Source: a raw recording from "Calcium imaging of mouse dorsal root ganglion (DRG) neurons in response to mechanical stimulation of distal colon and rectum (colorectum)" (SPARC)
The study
The authors keep the colorectum, spinal nerves and DRGs (T12 to S1) connected ex vivo in 32–34°C Krebs solution, stimulate the colorectum mechanically (distension, mucosal shear) and then chemically, and map which DRG neurons respond.

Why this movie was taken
It is one of many recordings, collected to characterise colorectal afferents and locate them in the ganglia. This is the T13 ganglion of mouse 20200322 (male, 18 weeks, zymosan group). VGLUT2 sensory neurons express GCaMP6f (brighter when calcium rises); widefield. The stimulus, read from the file name, is probably graded distension (steps from 15 to 60 mmHg); onset times are not recorded. Only a small share of a ganglion's neurons serve the colon. Top: fluorescence as deposited, reduced in size. Bottom: same field, aligned, showing each spot's rise over baseline relative to its surroundings (black none, white 4%), lightly smoothed; it hides field-wide changes, and focus shifts, movement or debris can light it up. Rings or crescents there when tissue shifts are probably dust. 175 frames, about 35 s (timed from this mouse's other recordings), one kept in 12, so brief events can be missed. Scale not recorded.

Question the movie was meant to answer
Do any neurons in this ganglion change calcium during the recording, and if so where, when and for how long?

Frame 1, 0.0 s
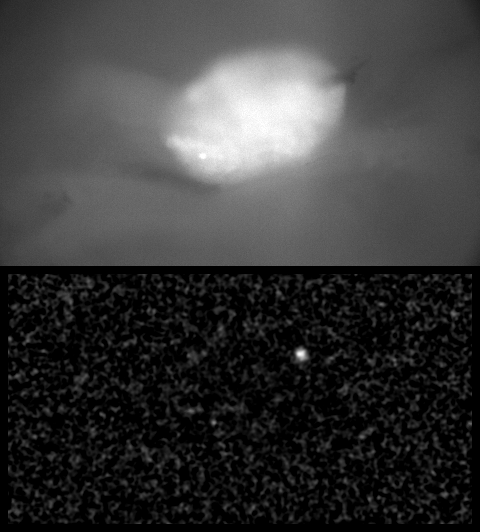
The T13 dorsal root ganglion holds the cell bodies of sensory neurons whose single axon splits, one branch running out through the spinal nerve to the body and the other toward the spinal cord. A few of these neurons supply the colorectum; in mice its splanchnic afferents lie in ganglia T10 to L1 (PMC12401814). When the gut wall is stretched, mechanically gated channels in their endings depolarise the membrane and start action potentials. Spikes reaching the soma open voltage-gated calcium channels, calcium binds GCaMP6f, and the cell brightens, then fades as calcium is pumped out and the indicator releases it. Distension, the probable stimulus here, should therefore pick out scattered stretch-sensitive cells. The zymosan treatment is usually used to sensitise such afferents, but one recording cannot test that.

The ganglion glows as a whole from resting GCaMP6f and out-of-focus light, so single somata barely stand out. One compact, soma-sized spot near the notch in the ganglion's margin is already well above its own baseline, so one neuron probably has raised calcium as recording opens. Its rise was not captured, so ongoing firing or an earlier stimulus could explain it. Near the opposite margin lies a tiny brilliant point, debris or a very bright cell, which does not clearly change; a separate faint spot beside it is slightly raised and may be a second neuron. The rest of the ganglion is near noise level.

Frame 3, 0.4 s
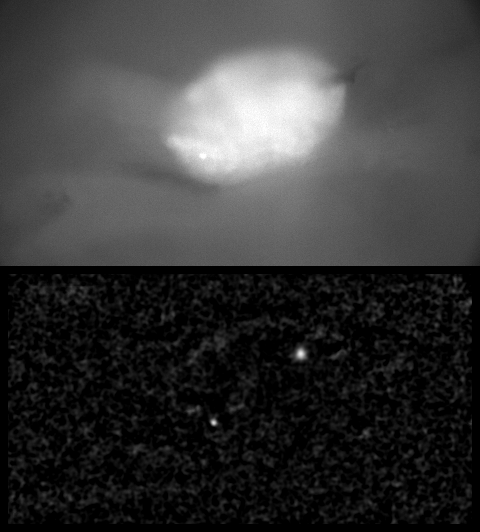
The neuron near the notch still holds raised calcium. Its soma-sized signal stays in place and dims only slightly over 0.4 s, as either continued but slowing firing or the early clearance of a calcium load would allow; this interval is too short to separate them.

A second, smaller spot beside the brilliant point brightens sharply by 0.2 s and holds at 0.4 s. It is probably a small or sharply focused neuron admitting calcium with a few spikes, since GCaMP6f responds within tens to hundreds of milliseconds. It forms its own dot in the fluorescence image, a little over one soma width from the brilliant point, which neither moves nor brightens, so a displaced bright object explains it poorly. The same site also lights up in this ganglion's fluid-shear recording, where the tissue does not shift. Faint arcs along the ganglion margin appear over the same interval and show a slight tissue or focus shift, but they are not soma-like. No other soma stands out, so there is no sign of broad recruitment.

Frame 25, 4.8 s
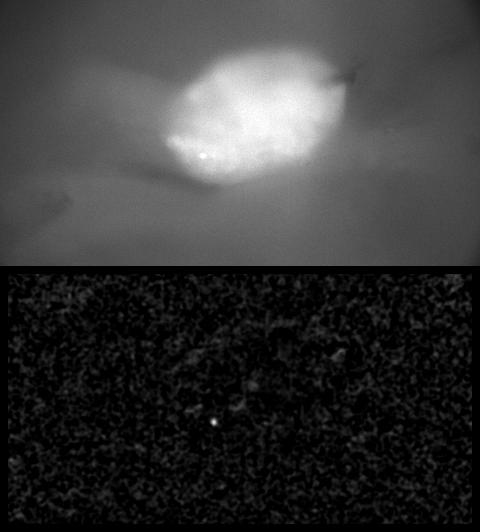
The neuron near the notch is clearing its calcium. Its signal stays high to 1.2 s, dims by 1.8 s, is faint by 2.6 s and is lost in the noise by 3.4 s, all without moving. Such a fall in place over about two seconds fits firing that has stopped or slowed sharply, with pumps and exchangers removing calcium and GCaMP6f releasing it; a focus shift would hardly dim this one cell so smoothly.

A weaker, soma-sized cell deeper within the ganglion is active over much of the same time. It flickers up at about 0.8 s and again at 1.8 s, climbs from 2.6 s to a peak near 4.0 s and has halved by 4.8 s. Its uneven rise suggests intermittent spikes followed by a denser burst, and it overlaps the first neuron rather than replacing it.

The small cell beside the brilliant point strengthens to a steady maximum from about 1.4 to 4.0 s, then starts to fall and has lost about a third by 4.8 s. The brilliant point stays put throughout, so sustained firing that then slows is the likelier cause. Without stimulus timing, none of the three can be tied to distension.

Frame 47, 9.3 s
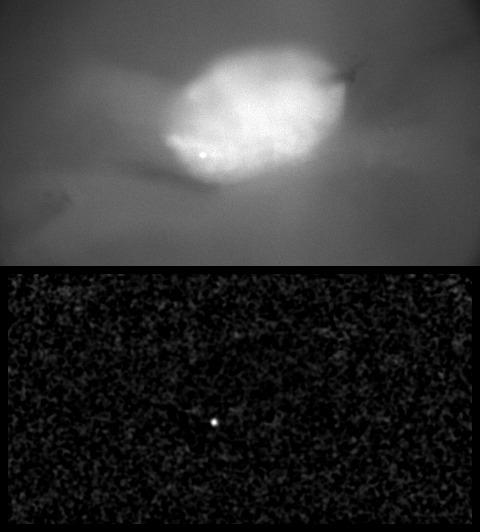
The deeper cell's response is over: its soma-sized signal is lost in the noise by about 5.6 s, as expected if a burst ended and calcium was cleared. The neuron near the notch shows no renewed rise; the thin crescent by the notch fades along with the marginal arcs and lies several soma widths from that cell, so it probably reflects tissue shift.

The small cell beside the brilliant point falls to about a quarter of its maximum at 5.6 to 6.6 s, then fires again. Its calcium climbs from 6.8 s in two steps, to a first crest near 7.2 s and a higher one near 9.0 s, and is just past that crest at 9.3 s. Arcs and margins are fading while it climbs, so a shift shared with the tissue does not explain it; renewed spiking that strengthens does.

Another candidate appears inside the far long margin. A broad, diffuse patch emerges at about 5.6 s, stays near its maximum to about 7.4 s and is gone by 9.3 s. It outlasts most of the arcs, which favours an out-of-focus neuron, but it arose on one of them and is nearly twice as wide as the clear somata, so movement remains possible.

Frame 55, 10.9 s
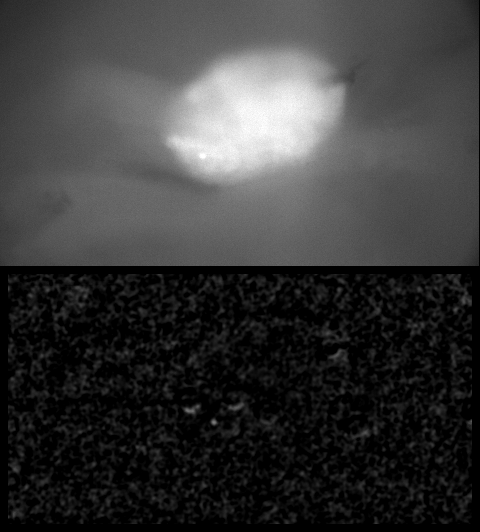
The small cell beside the brilliant point ends its second bout of firing. Its calcium dips slightly at 9.5 s, recovers at 9.9 s and then falls in place to less than half by 10.9 s. A drop over about a second fits firing that stopped, since GCaMP6f is fast enough to separate single spikes in these neurons at up to about 4 per second (PMC6513768), and the brief recovery suggests a last group of spikes.

The tissue also shifts: thin crescents appear from 9.9 s, and others emerge near the notch and along the opposite side of the ganglion. The brilliant point moves with this by only a small fraction of a soma width and changes little in brightness, whereas the cell beside it loses most of its signal. Movement may therefore distort the decay but is unlikely to cause it.

The neuron near the notch and the deeper cell show no new soma-sized rise, so their responses have not recurred, and no other neuron starts a convincing response.

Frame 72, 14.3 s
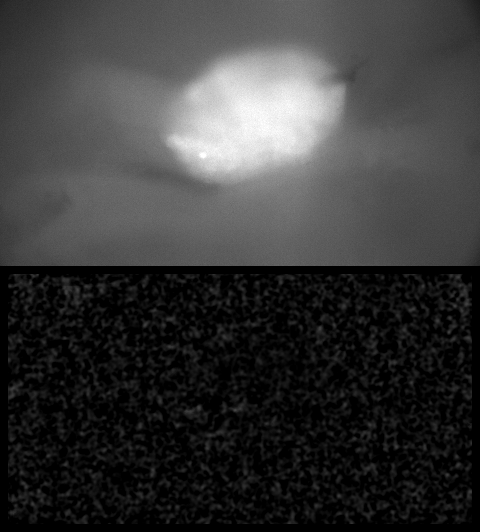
The ganglion returns to rest after one last weak response. The small cell beside the brilliant point, low at 11.3 s, rises modestly at 11.7 to 12.5 s and is lost by about 13.3 s. It reaches well under half of its earlier maximum, as a few spikes would produce, and it stays in place as a filled dot. Its activity has therefore dwindled from two long bouts to this short one.

The crescents near the notch, on the opposite side and beside the brilliant point persist to about 13.1 s, then fade together and are almost gone by 14.3 s. Separate neurons would rarely clear calcium in such step, and these shapes are not soma-like, so the tissue has probably settled back toward its reference position.

The neuron near the notch and the deeper cell stay at baseline, so any firing in them is too sparse to detect here.

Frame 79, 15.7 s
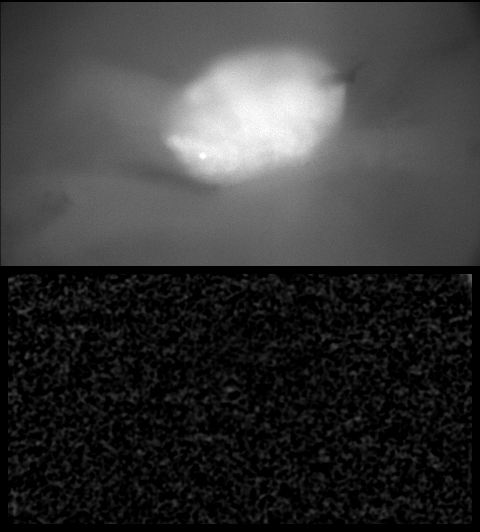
The ganglion stays at rest, with no neuron showing a calcium rise that stands clear of the noise from 14.3 to 15.7 s. The neuron near the notch and the deeper cell remain at baseline, and the small cell beside the brilliant point, active for much of the first 13 s, is now silent as well. Sustained firing, as in slowly adapting stretch afferents during a held distension, would probably keep somatic calcium raised. The quiet could therefore mean that the gut is not being stretched effectively now, that any responders have adapted, or that few cells here supply the stimulated region; without stimulus timing these cannot be separated.

A tiny, faint ring in the middle of the ganglion at 15.7 s is smaller and more hollow than the earlier soma-sized signals, so dust shifting relative to the tissue is likelier than a new response.

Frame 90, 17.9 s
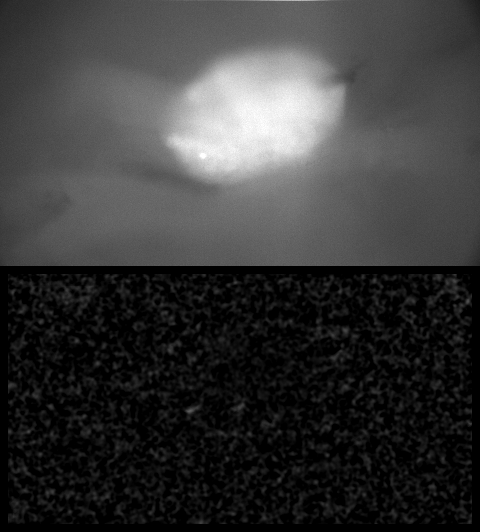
The ganglion's neurons remain at rest while the tissue shifts again: no soma shows a clear calcium rise from 15.7 to 17.9 s. The neuron near the notch has now stayed at baseline for over 14 s since its signal was lost, and the deeper cell for about 12 s, so whatever drove them has not returned strongly enough to load their somata. The small cell beside the brilliant point shows at most a trace near the noise limit.

The faint ring in the middle of the ganglion persists as thin, stacked arcs and is joined by a similar one at 16.5 s. By 17.9 s two slanted crescents lie nearer the brilliant point, with much the same spacing as that pair. Two neurons would brighten in place as filled somata, so these are probably two dust specks against which the ganglion moves back and forth.

The ganglion is held slightly displaced to about 17.5 s and then let go. Bath flow could do this, but comparable held displacements occur in this ganglion's other distension recording and not in its two fluid-shear recordings, so gut stretch pulling on the attached nerves is likelier. No detectable firing accompanies it.

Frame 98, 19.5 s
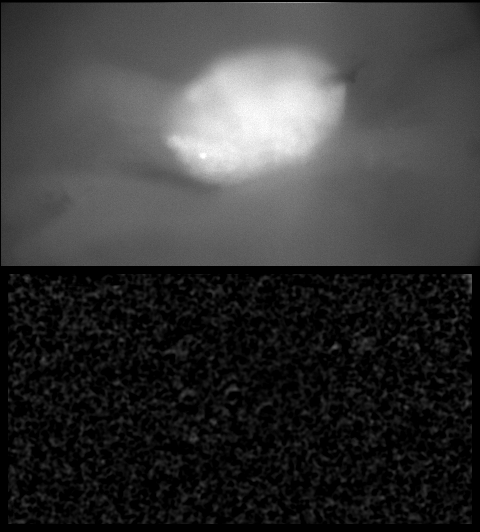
The ganglion's neurons stay at rest while the tissue moves again: no soma shows a filled, sustained calcium rise from 17.9 to 19.5 s. The paired crescents hold until 18.9 s, disappear together by 19.3 s, and return at 19.5 s as faint arcs curving the opposite way and lying slightly toward the far long margin. Two neurons would be unlikely to lose calcium in step within 0.4 s and then brighten again at displaced positions. This strengthens the case for two dust specks crossed by moving tissue, and a bare strip now exposed at the field's edge confirms that the whole image has shifted.

A thin streak near the notch at 18.7 to 18.9 s and a tiny speck there at 19.5 s keep time with these shifts and do not fill a soma, so they are not convincing evidence that the first neuron is firing again. The deeper cell also remains at baseline. Sparse spiking too weak to load the soma could still go undetected.

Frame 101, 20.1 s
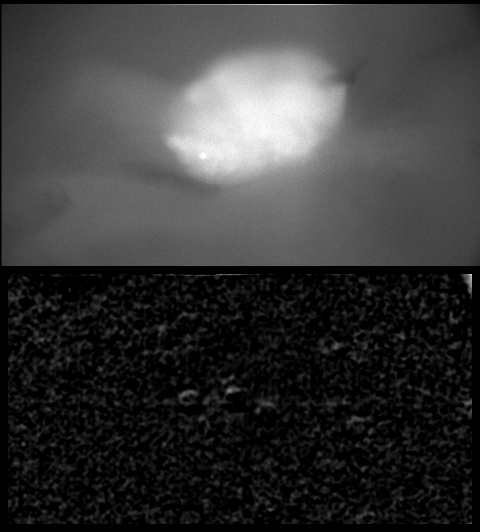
The ganglion is displaced again, and its neurons show no convincing calcium response. From 19.5 to 20.1 s the paired arcs strengthen step by step into hollow rings with a dark shadow on one side, a third arc appears beside them, and the bare strip at the field's edge widens. A firing neuron would load calcium through its whole soma and brighten as a filled patch, so these are probably dust specks that the tissue is sliding past. The drift runs steadily one way over these 0.6 s, as a slow pull on the attached nerves would produce. It could be a pressure step stretching the gut, since this ganglion's shear recordings show no such held drift, but no pressure record confirms it.

Near the notch a faint, broken patch is present by 20.1 s. It lies about four soma widths from the neuron that was active at the start, toward the dark notch itself, and rises with the rings, so movement explains it and that neuron stays at baseline. A tiny speck beside the brilliant point, strongest near 19.7 s, barely exceeds the noise; the small cell there may have fired a spike or two. The deeper cell remains at baseline.

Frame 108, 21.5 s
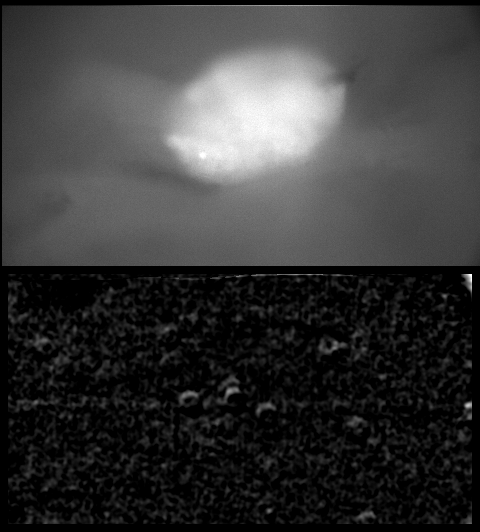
The ganglion is held in its displaced position, and no neuron shows a convincing calcium rise. The three arcs within it strengthen slightly and then hold as hollow rings with a shadow on one side, while the bare strip at the field's edge widens mainly by 20.9 s and changes little afterwards. The pull on the tissue has therefore probably levelled off, at a displacement of roughly half a soma width.

Similar faint patches now also appear well outside the ganglion, where no cluster of sensory somata is expected, and they emerge over the same second. That favours dust over recruitment of neurons, which should be confined to the ganglion.

The patch near the notch has become clearer, but it is a broken ring beside the dark notch, about four soma widths from the first neuron, whose own soma stays at baseline. It is therefore an effect of the shift rather than a weak response. The deeper cell stays at baseline. If a pressure step is pulling the tissue, this held stretch recruits no neuron here so far.

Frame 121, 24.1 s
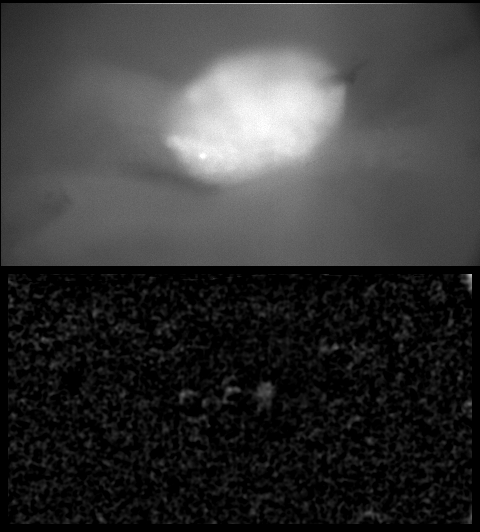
A neuron in the middle of the ganglion probably begins firing and loads its soma with calcium. A diffuse, filled, soma-sized patch emerges there at about 23.3 s, beside the third arc, and strengthens in place through 24.1 s. The displacement arcs were steady when it began and weaken at 24.1 s as the ganglion slips partly back, so the patch does not follow the movement as dust would. A rise over nearly a second fits calcium accumulating over repeated spikes, and the soft outline suggests a cell below focus.

This is not the deeper cell that responded near 4 s. Its centre lies more than one soma width away, and the two sites also respond separately in this ganglion's fluid-shear recording, so they are neighbouring neurons. The tissue return at 24.1 s may distort its size. A later smooth decay in place would strengthen the case.

The broken ring near the notch fades with the arcs, as movement predicts. One responder among many quiet cells would suit a sparse visceral supply. It starts nearly 4 s after the present displacement began, so if that is a pressure step the cell is not responding to its onset.

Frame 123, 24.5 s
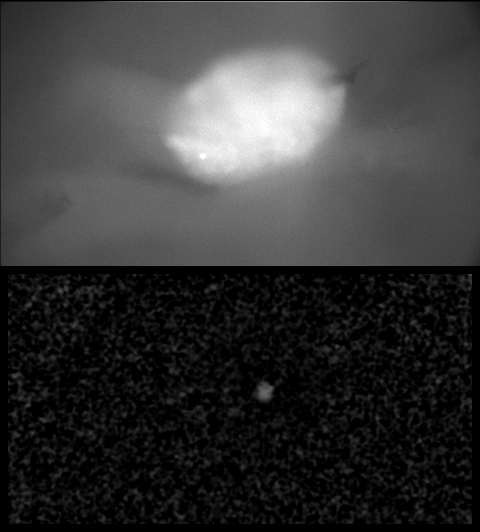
The neuron in the middle of the ganglion holds raised calcium, and the case that it is a real response is now much stronger. Between 24.1 and 24.5 s the ganglion slides back to its reference position: the dust arcs and the broken ring near the notch fade into the noise and the bare strip at the field's edge all but closes. The soma-sized patch instead stays in place, filled, brighter and more compact, so displacement is not producing it. Its sharper outline probably reflects the tissue coming back into register rather than calcium redistributing within the cell.

Calcium has now been up for about 1.2 s since the patch emerged and is still climbing, so the cell is probably still firing although the pull on the tissue is being released. It is the only neuron visibly raised: with movement gone, the cell near the notch and the rest of the ganglion lie at baseline, which suits sparse recruitment, though the trigger remains unknown.

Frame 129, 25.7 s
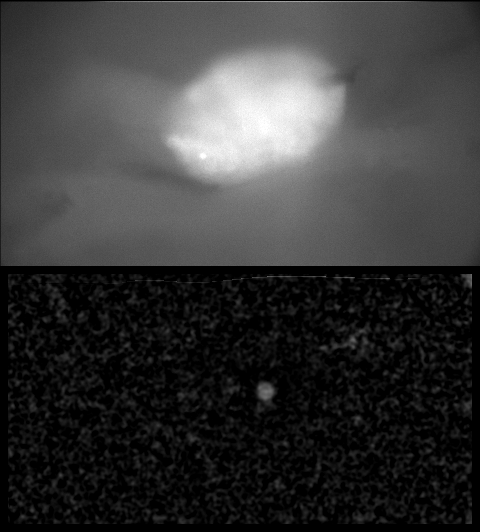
The neuron in the middle of the ganglion passes through its calcium peak. Its soma stays filled and in place; the signal rises about a quarter further from 24.5 s to a crest near 25.1 s, then slips by about an eighth by 25.7 s, some 2.4 s after the response emerged. Calcium entry with ongoing spikes therefore probably outpaced extrusion until about 25 s, after which firing slowed. This is a broad, rounded crest rather than a flat plateau, so it does not by itself show the steady discharge of a slowly adapting afferent; a burst of about two seconds followed by clearance would look the same. The crest falls while the ganglion rests in its reference position, so movement does not shape it.

Faint arcs near the brilliant point come and go without altering this soma, which further separates it from movement. At 25.7 s a weak, irregular patch appears at the notch, well away from the first neuron, together with a line at the field's edge, so a renewed shift explains it rather than that neuron firing again.

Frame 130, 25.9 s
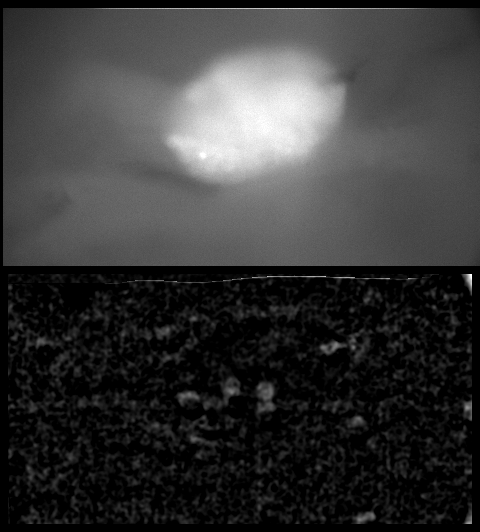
The ganglion is pulled abruptly out of position again, while the neuron in its middle probably still holds raised calcium. Within 0.2 s a bare strip opens at the field's edge and several crescents with dark shadows appear together, some outside the ganglion where no sensory somata are expected. Dust crossed by moving tissue explains these better than sudden recruitment of several neurons. The jump is close to a soma width, larger and faster than the drift near 19.5 s but in the same direction and starting about 6.4 s after it. Such regular, growing pulls suit graded pressure steps, applied for 5 s each in earlier work with a similar preparation (PMC6513768); a chance bath disturbance fits less well, though no pressure record confirms it.

The active soma stays in place but is about a fifth dimmer and less even, with a second lobe beside it where the third dust arc lay before. Calcium clearance is probably continuing, but the shift could add to the fall. The brighter patch near the notch is irregular and rises with the movement, several soma widths from the first neuron, so it does not show that neuron firing again.

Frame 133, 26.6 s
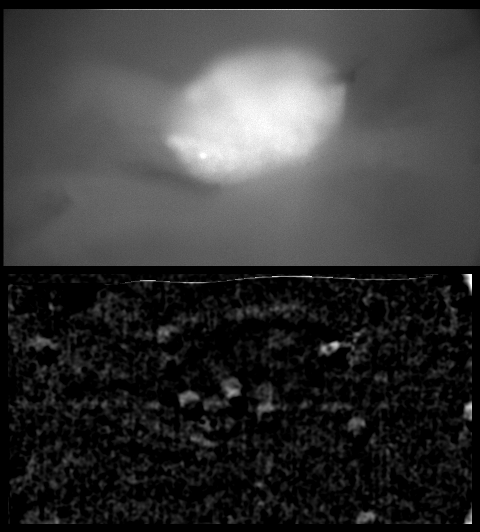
The neuron in the middle of the ganglion is probably clearing its calcium, which suggests that its firing has stopped or slowed. Its filled soma is still evident at 26.1 s, weaker by 26.4 s and only a faint trace at 26.6 s. Meanwhile the dust crescents around it strengthen or hold, so this cell fades against the general trend. The signal has fallen to under half of its crest near 25.1 s in about 1.5 s, as extrusion by pumps and exchangers and release from GCaMP6f would give once spike-driven entry dropped. The response has lasted roughly three seconds from its first appearance. The tissue is now more strongly displaced than at any earlier time, so if this is a pressure step, the stretch does not sustain the cell's firing.

The lobe beside it persists as the soma fades, so it is more likely the third dust arc than part of the neuron. A dust shadow could deepen the apparent fall; a soma still dark once the ganglion returns would confirm clearance. The patch near the notch sharpens into a small, hollow, irregular shape along with the crescents, well away from the first neuron, which shows no renewed firing.

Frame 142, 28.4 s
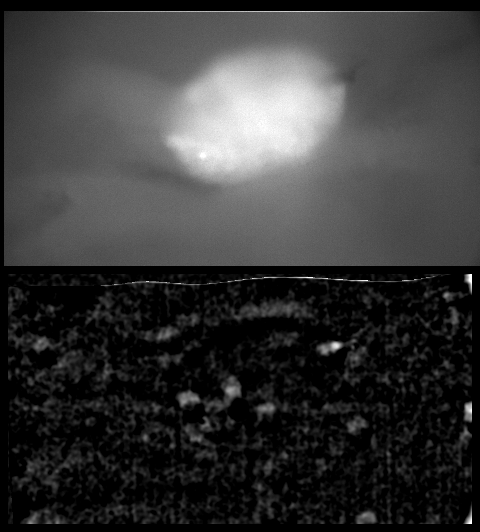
The neuron in the middle of the ganglion has probably finished clearing its calcium. The faint trace of its soma lingers to about 27.6 s and is lost in the noise by about 28.0 s, while the dust crescents on either side hold or strengthen. With spike-driven entry stopped, extrusion would return the soma to baseline in this way. The whole response, from first appearance to loss, therefore spans between four and five seconds. The lobe beside it remains, which supports reading it as dust. Because the ganglion has not slid back, a dust shadow could still hide a weak remainder.

The patch near the notch becomes brighter and more filled by 28.4 s, and a band along the nearby ganglion margin strengthens with it as the displacement grows slightly. The patch lies about four soma widths from the first neuron, elongated along the dark notch, and that neuron's own soma stays at baseline. It is therefore an edge effect of the shift and not renewed firing. No other soma appears recruited, although the tissue is now held displaced by about a soma width.

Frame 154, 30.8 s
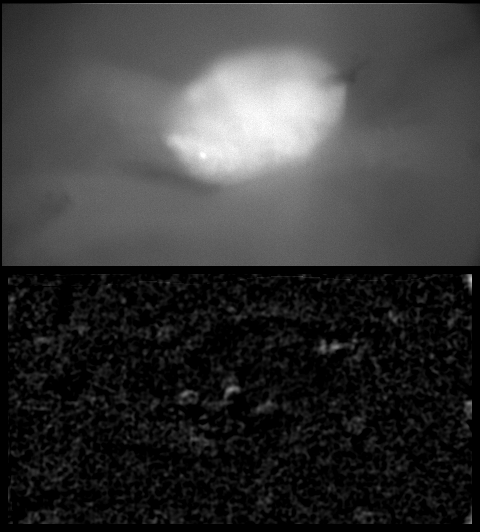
The ganglion springs most of the way back toward its reference position, and its neurons prove to be at rest. From 28.4 to 30.6 s the displacement holds almost unchanged. By 30.8 s the margin band, the bare strip at the field's edge and the patches outside the ganglion have nearly gone together. A hold of just under five seconds ended by so abrupt a step suits a pressure step being released from the gut, although pressure itself is not recorded here. Throughout it no neuron brightened, so the strongest pull recruited no detectable stretch response in this focal plane.

The patch near the notch stays steady during the hold, then shrinks to a thin, broken trace within 0.4 s, in step with the return, as an edge effect would. The first neuron, several soma widths away, remains at baseline.

The neuron in the middle of the ganglion does not reappear as a filled soma as the dust shadows shrink, which supports genuine clearance. Only a faint smear remains where the third dust arc lay, so a small residual signal is not excluded.

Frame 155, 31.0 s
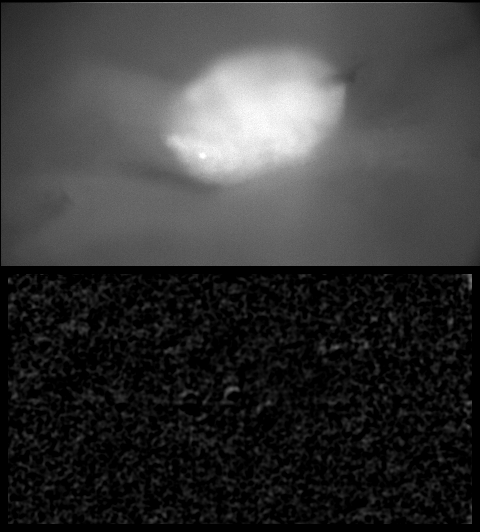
The ganglion settles further toward its reference position, and its neurons remain at rest. Between 30.8 and 31.0 s the trace by the notch fades almost into the noise as the shift relaxes, and the first neuron, several soma widths from it, shows no sign of renewed firing.

The faint smear beside the mid-ganglion neuron shrinks to a thin, slanted arc with a shadow on one side. A soma still holding calcium would be expected to stay filled as the tissue came back into register, as this cell did at 24.5 s. The smear was therefore probably dust, and the residual signal I left open at 30.8 s is now less likely. The neuron has probably returned to baseline, although a remainder below the noise would not be seen.

The other two dust crescents also persist, thinner or weaker and still hollow, so the return is not quite complete. No other neuron appears recruited.

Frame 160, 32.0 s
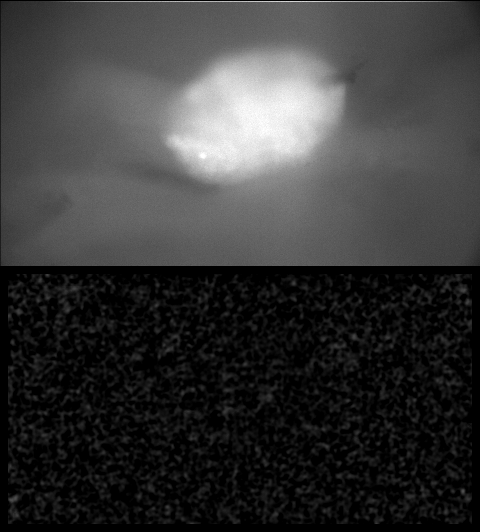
The ganglion comes back into register, and its neurons are at or close to rest. The dust crescents thin between 31.0 and 31.6 s and sink into the noise by 32.0 s, along with the trace by the notch, and the first neuron's soma holds no detectable extra calcium.

One possible exception lies in the middle of the ganglion. A very faint, diffuse patch, roughly soma-sized, appears at about 31.2 s at the site of the mid-ganglion neuron, is strongest near 31.6 s and has faded back toward the noise by 32.0 s. This is what a few spikes in an out-of-focus soma would look like, at about a third of that cell's earlier peak. It could also be a remainder uncovered as the dust shadow lifted, which I judged less likely at 31.0 s; the prompt fade fits neither cause better. It barely exceeds the noise, so it does not establish a second response. No other neuron appears recruited.

